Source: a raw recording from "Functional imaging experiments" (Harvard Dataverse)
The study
Two-photon imaging of one mushroom body output neuron type (MBON03, MBON04 or MBON22) in 27 tethered flies, each recorded in five 5-minute trials: alone, before, during, and 1 h and 2 h after a second fly enters the arena. Housing (single or group) is inferred from file labels.

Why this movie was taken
It is the fifth trial of one fly inferred to be single-housed, 2 h after the second fly entered, still together; the fly's alone trial is its control. A head-fixed adult female Drosophila on an air-supported ball expresses GCaMP6s and tdTomato in MBON22 (MBON-calyx) neurites. Three panels show one single-plane field: top, GCaMP6s (green, calcium); middle, GCaMP6s dF/F (black 0 or less, to pale yellow 1 or more; F0 is each pixel's 20th percentile); bottom, tdTomato (magenta, calcium-insensitive). 300 frames, 1.00 s apart, each a mean of 8 raw frames; 0.386 µm/pixel. No timed stimulus; walking and encounters are not shown. Rigidly aligned and smoothed, edges filled by reflection; focal drift, deformation and bleaching uncorrected, so changes shared with tdTomato may not be calcium. The authors excluded the first minute because laser onset appeared to affect fluorescence.

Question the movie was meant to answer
Does calcium in MBON22 neurites change over the trial, where and when, and is any change independent of tdTomato?

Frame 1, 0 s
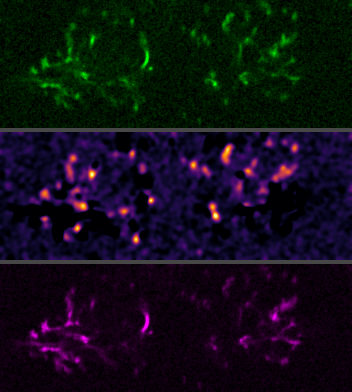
MBON22 (MBON-calyx) is a mushroom body output neuron whose neurites branch in the calyx, where projection neurons bring mainly olfactory input to Kenyon cell dendrites. In other work, MBONs pool signals from many Kenyon cells and pass them to downstream circuits. Synaptic drive and depolarization should raise neurite calcium, brightening GCaMP6s over a second or so, whereas tdTomato reports only how much neurite lies in the plane. This trial asks whether calcium changes in a fly inferred to be single-housed that has spent 2 h with a companion; calling any change social would need the alone trial and behaviour.

The neurites form two sparse arbors with a gap between them, probably the two hemispheres' calyces, plus a curved process near the inner edge of one. Both markers label the main branches, but many small GCaMP6s-bright tips carry little tdTomato, which could mean more calcium or simply different marker levels. High dF/F is confined to scattered puncta and short segments, while stretches of the thicker branches are at or below baseline. That mosaic, often high beside low, suggests a slightly different position or focus as much as local activity. Laser onset also affects this first minute, so resting calcium cannot yet be judged.

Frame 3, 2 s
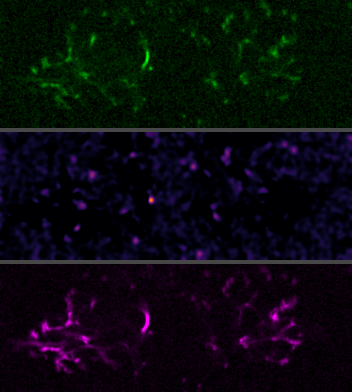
GCaMP6s falls along MBON22 neurites in both arbors together, by about 30 to 40%, as if the neurons were relaxing from a higher-calcium state at the start of recording. Nearly every high-dF/F tip and segment weakens in place at 1 s and is close to baseline by 2 s. tdTomato in the tips drops by less than a tenth, and in the main branches it rises slightly, so loss of focus does not explain the fall, although the faint branches coming into view show that a small plane shift has begun.

A shared fall in drive, or calcium clearance after a brief activation, could produce this; GCaMP6s decays over about a second or more. The unlabelled surroundings dim too, but they do so in both markers, and the neurites still lose a third of their GCaMP6s after that background is allowed for. Because the fall follows laser onset, a light-evoked response or rapid GCaMP6s photophysics is as likely as a spontaneous change. The punctum beside the curved process fades last, still the highest at 2 s, perhaps through local retention or slight movement.

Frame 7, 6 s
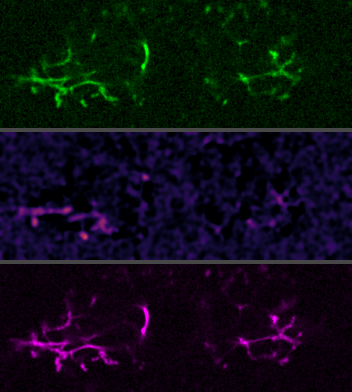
MBON22's neurites move through the focal plane, and their GCaMP6s starts to recover from the onset fall. Between 2 and 6 s tdTomato in the straight and arched branches of one arbor rises about 2.4-fold, while it halves in the bent side branch's tips and the small fork. GCaMP6s follows the same exchange: the main branches are dimmest at 2 s and climb from 3 s, whereas the tips fade until about 5 s, so the dF/F map is almost empty at 3 to 4 s only because neither set of neurites is bright yet. The curved process lengthens at one end in both markers, so its new dF/F spot is probably neurite entering the plane, and the late-fading punctum beside it leaves both markers, which makes local calcium retention unlikely.

Movement is not the whole story. Relative to tdTomato, GCaMP6s rises by about 70% in both arbors in step, and it is still rising at 6 s. A shared depolarization of the neurons could add this calcium, but recovery from the laser-onset effect would look the same, and onset is only seconds away.

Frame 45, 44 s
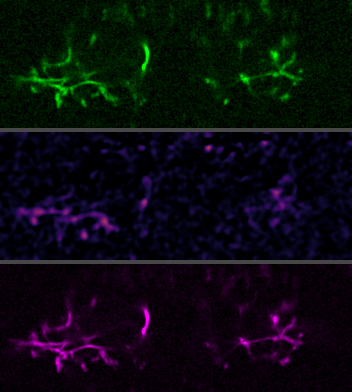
MBON22's GCaMP6s rises until about 10 s and then drops sharply, by about 15% in both arbors between 10 and 13 s, while tdTomato stays almost level. A shared calcium rise and fall would fit, since the drop takes one to three GCaMP6s decay times and reaches both sides together, but adaptation to the laser remains as likely this early in the trial.

The later swings are mostly movement. dF/F along the straight and arched branches is high at 12 s, lower at 13 to 16 s, high again at 19 s, intermediate at 25 to 34 s, nearly lost at 42 s and back at 44 s. tdTomato in the straight branch makes the same dip at 16 s, return at 19 s and low at 42 s, and the bent side branch's tips are faintest in both markers when the main branches are brightest, so the brain is probably rocking between two depths. The plane also drifts slowly: tdTomato in these main branches falls by about a quarter from 8 to 44 s while the bent branch regains some of its own. The other arbor follows more weakly, mainly around its branch point. Slow synaptic drive is therefore not needed to explain a signal that is neither steady nor independent of tdTomato.

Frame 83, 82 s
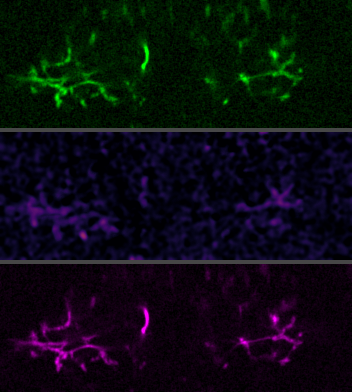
MBON22's signal keeps shifting between two sets of neurites, mainly because the brain moves in depth. Along the straight and arched branches, GCaMP6s dF/F peaks at 50 s, is low at 57 s, partly recovers by 63 s and flashes for a single second at 79 s. tdTomato rises in the straight branch by about a quarter at 50 s and by over 40% at 79 s, and each time it drops in the bent side branch's tips, so these peaks are movement rather than synaptic drive. The spots at the curved process's ends switch in the same way.

Under that exchange is a smaller change the two arbors share. At 67 and 72 s GCaMP6s falls 6 to 8% relative to tdTomato in both, and recovers within about two seconds. A brief common loss of drive to both neurons is possible, at a speed GCaMP6s can follow, and these dips lie outside the laser-onset minute. By 76 to 82 s weak dF/F spreads over side branches of this arbor and the connecting branch of the other, as expected of an intermediate plane, with little sign of a separate calcium rise.

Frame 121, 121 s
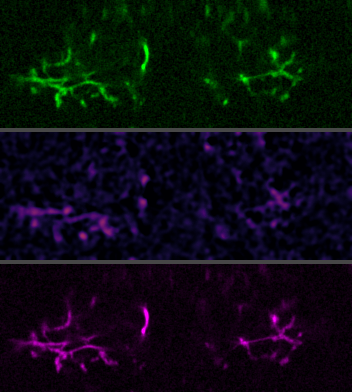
MBON22's short isolated neurite, above the arbor that has led so far, brightens in GCaMP6s without any tdTomato gain, the clearest marker-independent change yet. Its GCaMP6s rises about 30% between 82 and 96 s, falls back by 105 s and is up again, nearly 40% above its 82 s level, by 110 s. Its tdTomato stays within about 6% throughout, and the rise does not follow the position changes of the main branches. Local calcium entry could explain it; so could a neighbouring GCaMP6s-rich process with little tdTomato moving into the plane.

The two arbors also share a dip. At 108 to 109 s GCaMP6s is 5 to 9% low relative to tdTomato on both sides, so dF/F is almost gone, and by 116 s it is 6 to 8% high. A common fall and rise in synaptic drive would fit, well after laser onset.

Movement enlarges the pattern: tdTomato in the straight branch rises about 20% between 108 and 115 s, when its dF/F returns, and rises less at 88 to 90 s. The curved process's ends light with the main branches and its middle lights when they fade, as two depths would produce.

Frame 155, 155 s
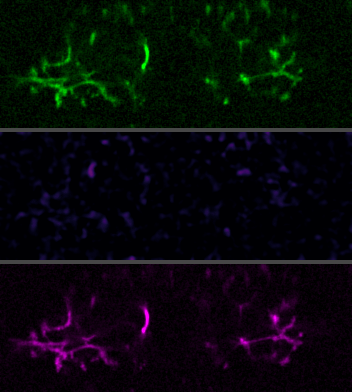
MBON22's neurites alternate between two depths, and the dF/F pattern alternates with them. The straight and arched branches are bright at 126 to 127 s, dim at 132 s, bright at 133 to 138 s, weak at 144 s, recovered at 149 s and almost gone at 155 s. tdTomato in the straight branch follows every step, up about 40% at 135 s and about 20% at 138 and 149 s, while it falls in the bent side branch's tips. The curved process's ends switch with the branches, so movement explains most of this.

At 135 s the main branches stand out only because they are well focused: relative to tdTomato, GCaMP6s is about 10% low in both arbors. It is 3 to 6% high by 138 s, and 6 to 8% high at 150 s. These shared changes last one to three seconds and could be brief losses and gains of calcium in the two neurons, although the large displacement at 135 s calls for caution there. The isolated neurite stays well above its level at 82 s, somewhat brighter when the main branches are out of focus, with steady tdTomato. Its slow rise is therefore not explained by the rocking alone.

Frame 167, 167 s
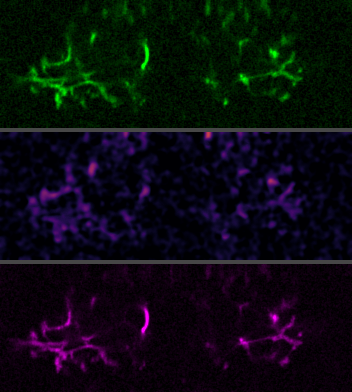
MBON22 passes through a shared low at 158 s and then climbs in both arbors. At 158 s dF/F is almost absent everywhere and GCaMP6s is 9 to 10% low relative to tdTomato on both sides; by 167 s it is 6 to 9% high. Across that climb GCaMP6s gains about 20% in each arbor while total tdTomato hardly changes, so a modest calcium rise in both neurons, from common synaptic drive, is the best explanation. It comes in steps with small reversals, too slow for a single GCaMP6s transient.

Where the rise appears depends on depth. At 165 s the straight and arched branches light along their length; by 167 s that line has broken up, and the bent side branch and lower twigs lead. tdTomato makes the same exchange, falling about 15% in the straight branch and rising about a quarter in the bent branch's tips, so the swap is a plane shift rather than a change of synaptic input. The other arbor's branch point and nearby punctum stay raised through it. The isolated neurite remains high with steady tdTomato at both depths.

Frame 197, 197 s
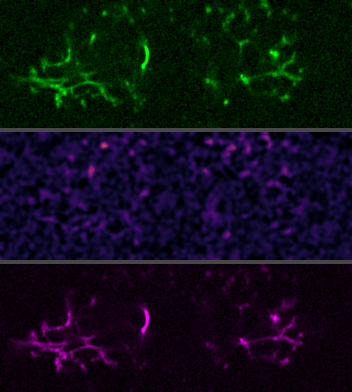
MBON22's shared signal falls back after 167 s, and brief changes of depth then flash the main branches. By 171 s GCaMP6s is 4 to 5% low relative to tdTomato in both arbors, a drop of more than a tenth in four seconds that could be calcium clearing after the previous rise. At 173 to 174, 179 and 187 s the straight and arched branches light along their length for a second or two. tdTomato in the straight branch rises at each flash, by 20 to 50%, and falls in the bent branch's tips, small neurites above the arbors are streaked at 187 s, and the curved process shows its two end spots. GCaMP6s relative to tdTomato is not raised at any of these moments, so they are movement, not depolarizations.

The better calcium candidate comes just after the last one: between 186 and 189 s both arbors go from about 5% low to 5 to 8% high relative to tdTomato. By 192 s the main branches are dim again and the isolated neurite and side branch lead. At 197 s weak dF/F covers even the unlabelled gap, but the gap brightens in both markers, so this is shared background rather than MBON22 calcium.

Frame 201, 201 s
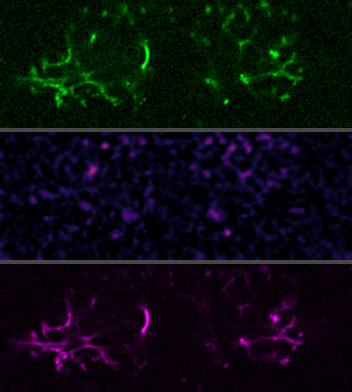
MBON22 stays in its low calcium state, with no neuron-wide rise from 197 to 201 s and a small shared dip at 199 s, when GCaMP6s is about 7% low relative to tdTomato in both arbors. The weak, fleeting signal along the arched branch's outer end at 199 to 200 s coincides with slightly stronger tdTomato there, so it is probably focus. The haze over the unlabelled gap thins in both markers over these few seconds without any matching loss of neurite structure, as fading background would.

What remains is local: the isolated neurite stays elevated throughout with steady tdTomato, and by 201 s small patches near the inner edge of each arbor and a punctum below the other arbor stand out. Local calcium could differ there, but these small neurites are also the most sensitive to focus. Those above the arbors soften in both markers at 199 s and are compact again at 201 s, so a brief plane shift is likely. The isolated neurite stays high through it, so it is not a simple readout of that movement.

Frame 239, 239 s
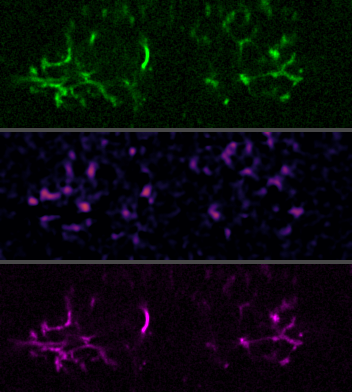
MBON22's signal settles into the bent side branch, its outer tips, the small fork and the lower curved process, mainly because the plane drifts slowly toward them. From 201 to 239 s tdTomato rises about 13% in the bent branch's tips and falls by a sixth in the straight branch, and GCaMP6s moves the same way. In the tips, however, GCaMP6s gains about 30%, more than tdTomato does, so some added local calcium is possible; faster fading of tdTomato could also widen that difference. By 239 s a small spot beside the curved process's lower end appears in both markers, as expected of drift.

The pattern is broken briefly. At 225 s the tips lose about 30% of their tdTomato while the straight branch gains, a sudden displacement, and it happens again at 236 s. At 225 s GCaMP6s is also 10% low relative to tdTomato in both arbors, recovering by 227 s, and a similar shared dip of 6 to 8% at 211 s comes without any large displacement. A short common fall in drive to both neurons could cause that one. The isolated neurite stays high throughout with level tdTomato, changing little at either displacement.

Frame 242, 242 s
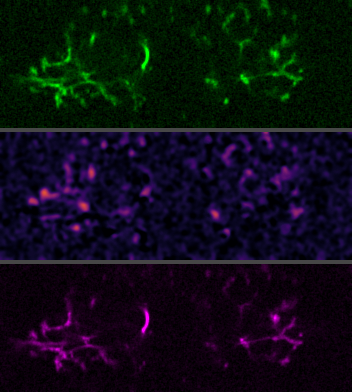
MBON22 holds the same patchy pattern through 242 s, with one small fluctuation shared by both arbors. GCaMP6s is 5 to 7% low relative to tdTomato at 241 s and 2 to 4% high at 242 s on both sides. The bent side branch's tips and the fork grow brighter at 242 s although tdTomato in the tips does not, so this small gain could be calcium entering both neurons. The unlabelled gap brightens as well, but in both markers, so it is shared background, and the neurites gain on top of it.

The neurites above the other arbor blur at 240 to 241 s and are more compact again at 242 s in both markers, suggesting another brief plane shift. tdTomato in the bent branch's tips also varies by about 10% over these three seconds, so their sustained strength still owes much to position. Most of the straight and arched branches remain near baseline, where the present plane cuts them poorly; their low dF/F is therefore weak evidence that those branches are inactive. The isolated neurite stays high, with little change.

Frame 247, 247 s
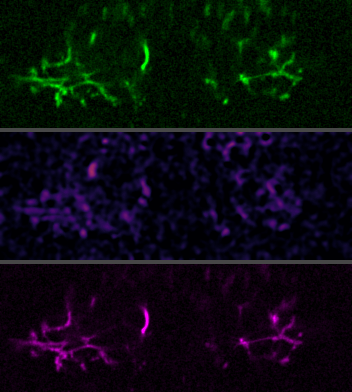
MBON22 leaves its patchy state in steps that combine a change of plane with a small calcium-like rise and fall. At 243 s GCaMP6s strengthens together in the bent side branch's tips, the fork, the curved process and spots in the other arbor, and is 5 to 6% high relative to tdTomato in both arbors. By 245 s it is 2 to 6% low, a fall of one to two seconds that suits GCaMP6s. Much of the loss in the tips is movement, though: their tdTomato drops about 13% while that of the straight branch rises by nearly a fifth.

The bent branch partly recovers at 246 s and dims again by 247 s, when dF/F appears along the straight branch and diffusely in both arbors. tdTomato makes the same exchange and neurites above the arbors streak in both markers, much as at 187 s, so the brain has moved again. GCaMP6s is also 3 to 4% high relative to tdTomato in both arbors at 247 s. The isolated neurite rises to a high at 245 s, just as the other sites fall, with steady tdTomato, so it follows neither the movement nor the signal the two arbors share.

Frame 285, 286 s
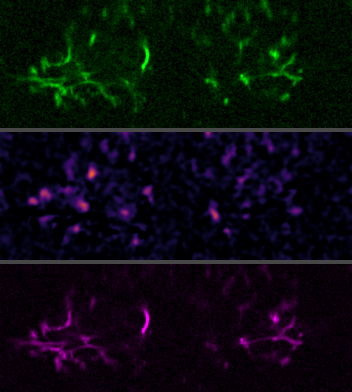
MBON22's main branches flash at 248 s and the patchy pattern is back by 249 s, as the tissue swings out of one plane and returns. At 248 s the straight branch and the other arbor's branch point reach their strongest signal of the interval; tdTomato rises in both and drops in the bent side branch's tips. GCaMP6s is 5 to 6% high relative to tdTomato in both arbors at 248 and 249 s, on either side of that displacement, so a modest shared calcium rise probably accompanies it.

The tips, fork, isolated neurite, curved process and the other arbor's inner-edge punctum then persist, weak at 257 and 266 to 270 s and peaking at 272 s. Shared GCaMP6s lows of 4 to 6% relative to tdTomato at 257 to 258 and 267 s could be brief falls in drive. The 272 s peak is largely focus: from 266 s tdTomato in the tips gains about 14% against about 24% for GCaMP6s, and both reverse at 273 s as the straight branch returns. Similar exchanges at 276 and 279 s send signal to the main branches, and by 286 s the patchy sites lead again. The isolated neurite remains high at either depth, with level tdTomato.

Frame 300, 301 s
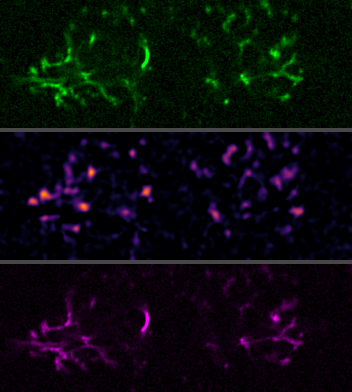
MBON22 ends the trial in the same patchy pattern, set mainly by the plane, with only a small shared calcium-like rise. GCaMP6s grows in the bent side branch's tips, the fork and the curved process's lower end by 291 s, dips at 298 s and is high again at 301 s. tdTomato in the tips rises about 10% by 291 s, falls about 16% from 297 to 298 s and recovers by 300 to 301 s, while the straight branch does the opposite at 298 s. That dip is therefore another brief displacement, like those at 247 and 279 s. At 300 to 301 s GCaMP6s is also 3 to 5% high relative to tdTomato in both arbors, which leaves room for a little shared calcium. The unlabelled gap does not brighten, so background does not explain the late strength.

Across the trial the large, local dF/F changes mostly follow tdTomato and so report movement. What tdTomato does not explain is smaller or slower: fluctuations of a few percent that both arbors share, and the gradual rise in the isolated neurite, which ends about 70% above its GCaMP6s level in the second minute's first 20 seconds. Those are the best evidence for calcium.

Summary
MBON22 (MBON-calyx) is an atypical output neuron with one cell per hemisphere, dendrites in the calyx, pedunculus and lateral horn, and terminals in both crepines (PMC4273437). The two arbors here are therefore probably two cells. Their GCaMP6s falls 30 to 40% in the first 2 s, recovers by 10 s and drops about 15% by 13 s, all within the laser-onset minute. From 2 to 6 s the plane shifts, replacing bright tips with the straight and arched main branches. For the rest of the trial the brain rocks between two depths and slowly drifts back: main branches flash, as at 50, 79, 135, 187 and 248 s, while the bent branch's tips and fork dim, and after about 207 s the tips lead. tdTomato makes the same exchanges. Beneath them GCaMP6s fluctuates by a few percent in both arbors together, with lows at 67, 108, 135, 158, 211 and 225 s and a climb from 158 to 167 s, and an isolated neurite brightens steadily from about 85 s.

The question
Mostly answered. The striking local dF/F changes are not independent of tdTomato: after the first minute, fast changes in the two markers correlate at 0.8 to 0.9 in main branches, tips and fork. A smaller part is independent. Relative to tdTomato, GCaMP6s fluctuates by 3 to 4% (standard deviation; extremes near 10%), correlated at 0.91 between arbors, weakly related to depth and absent from the background. This is probably calcium, though residual movement is not excluded. The isolated neurite's GCaMP6s gains about 70% with level tdTomato. By contrast, the overall 20 to 30% rise of GCaMP6s relative to tdTomato is no evidence of calcium, because tdTomato fades by about a fifth while GCaMP6s stays level. In the same fly's alone trial the shared fluctuation is larger, 9 to 12%, and 7 to 10% at 1 h. Movement is also greater in the alone trial, and one fly without behaviour cannot make the difference social.

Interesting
1. MBON22's dF/F map at 301 s resembles that at 0 s, and tdTomato shows why: its resemblance to the first frame rises from 0.71 after the early shift to 0.92 at the end. The brain has drifted back toward its starting plane. The early fall in both arbors is separate, and a low in GCaMP6s relative to tdTomato at 2 to 5 s, recovering by about 10 s, recurs in the alone and 1 h trials, as a laser-onset effect would. Confident. Test: match frames to a tdTomato z-stack, and start the laser well before recording.

2. The two MBON22 cells share their small fluctuations within about a second. Common input or a whole-brain state, perhaps tied to walking, could couple them; a detector or laser change is unlikely, because the background and isolated neurite do not follow. Moderate confidence. Test: volumetric imaging with tracked walking, repeated with a calcium-insensitive green protein, then silencing Kenyon cells.

3. The isolated neurite and the other arbor's inner-edge punctum gain about 70 and 50% in GCaMP6s, with flat tdTomato, and barely follow the shared fluctuation. They may receive local input, or may belong to another labelled cell. Both were also bright at 0 s, so return of the starting plane could contribute. The gain is clear, its cause uncertain. Test: trace these neurites in a z-stack and label single cells.

